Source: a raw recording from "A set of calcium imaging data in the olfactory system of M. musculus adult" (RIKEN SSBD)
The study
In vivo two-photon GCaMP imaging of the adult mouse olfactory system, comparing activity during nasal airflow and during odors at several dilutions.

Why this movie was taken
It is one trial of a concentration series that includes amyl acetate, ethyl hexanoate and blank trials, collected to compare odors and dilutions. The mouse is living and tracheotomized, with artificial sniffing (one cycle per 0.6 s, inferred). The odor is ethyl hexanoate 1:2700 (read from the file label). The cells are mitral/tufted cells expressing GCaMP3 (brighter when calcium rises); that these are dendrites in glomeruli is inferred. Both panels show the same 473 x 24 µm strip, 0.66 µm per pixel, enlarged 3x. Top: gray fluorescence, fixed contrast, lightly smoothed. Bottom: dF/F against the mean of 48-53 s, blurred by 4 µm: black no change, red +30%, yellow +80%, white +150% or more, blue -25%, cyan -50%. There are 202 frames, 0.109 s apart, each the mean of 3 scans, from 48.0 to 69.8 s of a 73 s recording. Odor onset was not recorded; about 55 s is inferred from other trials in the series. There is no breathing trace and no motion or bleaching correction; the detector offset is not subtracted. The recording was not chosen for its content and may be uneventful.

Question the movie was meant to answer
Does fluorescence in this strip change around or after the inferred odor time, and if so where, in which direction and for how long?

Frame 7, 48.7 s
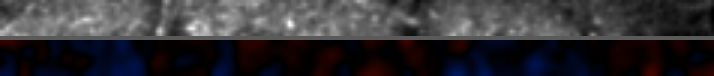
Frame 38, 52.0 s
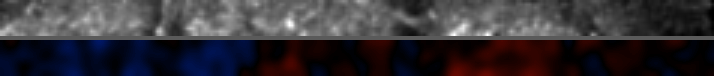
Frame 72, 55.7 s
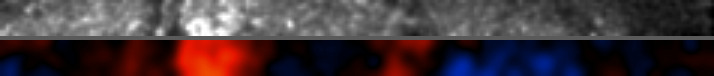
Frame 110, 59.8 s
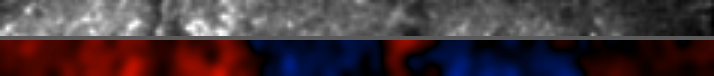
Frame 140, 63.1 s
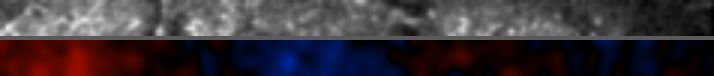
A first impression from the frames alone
Odor-period suppression removes the airflow rhythm instead of only lowering the signal. From about 55.0 to 60.9 s these dendrites sit near or slightly below the trough of their cycle with only a remnant of the 0.6 s pulse, while other glomeruli keep pulsing in the same frames. Past the second gap, pulsing restarts within a frame or two. Bleaching or a steady focal shift would not erase a rhythm so selectively. Plausible causes are odor antagonism of mechanosensitive sensory neurons, presynaptic inhibition of their axons, or a fast clamp of the tufts by interneurons. A real rhythm flattened near the calcium floor of GCaMP3 could also look like this.

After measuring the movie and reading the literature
Odor silences the airflow rhythm in some dendrites
In one trial in one mouse, a faint fruity odor removed about 70% of the calcium pulse that normally follows each artificial sniff in 2 of 6 measured stretches of smell-relay dendrites, and one of the two regained it within about a fifth of a second when the odor period ended.

First, what could not be tested: nasal flow was not recorded, no second ethyl hexanoate trial was available, and sensory axons were not imaged. The cause is therefore inferred, from one mouse.

Before odor, dendrites across the strip brighten with each artificial sniff, at 1.67 Hz in five of five trials. During ethyl hexanoate 1:2700, two of six regions lose most of that pulse: from 6.8 to 1.7% past the second gap and from 7.5 to 2.3% between the gaps. The loss appears in 11 of 11 sub-columns, and the rhythm did not move to another tested frequency. The other four regions are excited. Averaging of scans and smoothing were the same throughout and cannot make this selective change.

Is the rhythm removed rather than merely lowered? Both change. Mean brightness past the second gap falls 13%, below the former trough. A uniform 13% dimming cannot shrink a pulse by 74%. After drift correction, cycles at -7 to -11% carry 4-7% pulses with ethyl hexanoate but 15-17% in two cycles of the blank and two post-odor cycles of amyl acetate 1:2700. At the lowest levels no such comparison exists, so a calcium floor remains possible.

The Tuft rhythm is also weaker in three of three amyl acetate trials, to 0.54, 0.63 and 0.68 of baseline, against 0.87 in the one blank. The near-complete loss is seen in one of four odor trials. The middle region differs: it is excited by stronger amyl acetate, and after ethyl hexanoate its pulse stays weak, whereas Tuft recovers in one or two frames.

The strongest result against a purely glomerulus-specific cause is at onset. In 16 of 16 region-trials outside G2 and the second gap, the signal dips together at 55.0-55.5 s, even in regions excited a sniff later; the blank shows 0 of 4. A brief flow disturbance or fast general inhibition would do this. A lasting flow change fits less well, since equal dilutions of two odors give 0.26 and 0.68 and the left region can be cut more than Tuft.

My best reading, at about 60%, is that odor withdraws airflow-evoked excitation from selected glomeruli. Suppressed mitral/tufted calcium is known to accompany reduced glutamate and to persist under GABA-B block; others attribute suppression to interglomerular inhibition. Loss of the clean-air rhythm itself was not found described in the passages read, but the probable source paper (Iwata et al. 2017) could not be opened. I rate it a new case of a known kind.

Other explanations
1) Nasal airflow changed by odor delivery (about 22%; not testable without flow). FOR: all 4 regions that still pulse are odor-excited, so they are not an airflow control. In 16 of 16 region-trials (L, Mid, Tuft, far; 4 odor trials) the signal dips at least 2.5 SD below its cycle template at 55.0-55.5 s, against 0 of 4 in the blank; such dips occur in 7-11% of blank windows per region, and in all 4 regions together in 1 of 57 overlapping windows. This supports a brief common disturbance, or fast general inhibition, at onset. AGAINST: G2 shows no dip (0 of 4) and the second gap 1 of 4; at equal dilution Tuft falls to 0.26 with ethyl hexanoate but 0.68 with amyl acetate; late in amyl acetate 1:100 L falls (about 10 to 4.0%) more than Tuft. The blank keeps 0.87 although G2 rises and Mid falls at 56-61 s (14.5%, -6.5%), so its valve may have switched or traces of odor were present.
2) Real rhythm flattened near the GCaMP3 floor (about 15%). FOR: ethyl hexanoate Tuft is below its troughs. AGAINST: the partial dissociation above.
3) Bleaching, focus or motion (<3%). Mean displacement <=0.23 px; sniff-locked displacement <=0.05 px. A 13% dimming cannot scale a rhythm down 74%. AGAINST this dismissal: Tuft texture correlation falls to 0.928 from 0.989 between pre halves; amyl acetate gives 0.939-0.965 and the blank 0.994, so it follows odor, and a small plane shift is not strictly excluded.
These can co-exist. Receptor antagonism, presynaptic inhibition and interneuron clamp are all untested.

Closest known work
Nearest opened: PMC8059884 (Moran et al. 2021): suppressive mitral/tufted calcium responses nearly always accompany reduced glutamate in the same glomerulus, with receptor-level inhibition among the suggested causes. Same: odor suppression of mitral/tufted signal below baseline. Left as new: measuring the clean-air sniff rhythm itself through the suppression, and its near-complete, odor-dependent loss.
PMC6597857 (opened): artificial inhalation, GCaMP6f; inhalation-linked suppression in 9% of mitral and 2% of superficial tufted responses; clean-air responses rare.
PMC8578712 (opened): suppression persists under GABA-B block.
PMC7378796 (opened): sniff-locking without odor.
PMC3027679 (opened): rat, airflow alone imposes a rhythm and flow rate alters it; supports the flow rival.
PMC11908152 (opened): suppressed and non-monotonic glomeruli, attributed to interglomerular inhibition; this favors a bulb cause.
PMC7335155 (opened): antagonism between odors in sensory neurons, not against airflow.
PMC13116878 (opened): basal glomerular activity is partly airflow-driven.
Only passages were read, not whole papers.

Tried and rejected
'Other glomeruli keep pulsing, so flow is unchanged': rejected, 4 of 4 such regions are odor-excited. 'Suppression precedes excitation, so the cause is input-level': dropped, the difference is about one frame. A simple law linking lower mean to smaller pulse: pooled correlation 0.52, wide scatter, so partly true. The earlier dissociation used uncorrected cycles at -11 to -15%; slow drift of -8.6% in amyl acetate 1:2700 inflated it, and it was narrowed to -7 to -11% after drift removal. Positive control: the same fit finds 7.5-9.9% amplitude in all 5.5 s windows of the blank. Two motion scripts failed on code errors; the rerun worked. Residual phase was not interpreted. A guessed PMC id for Economo et al. 2016 was not in the collection.

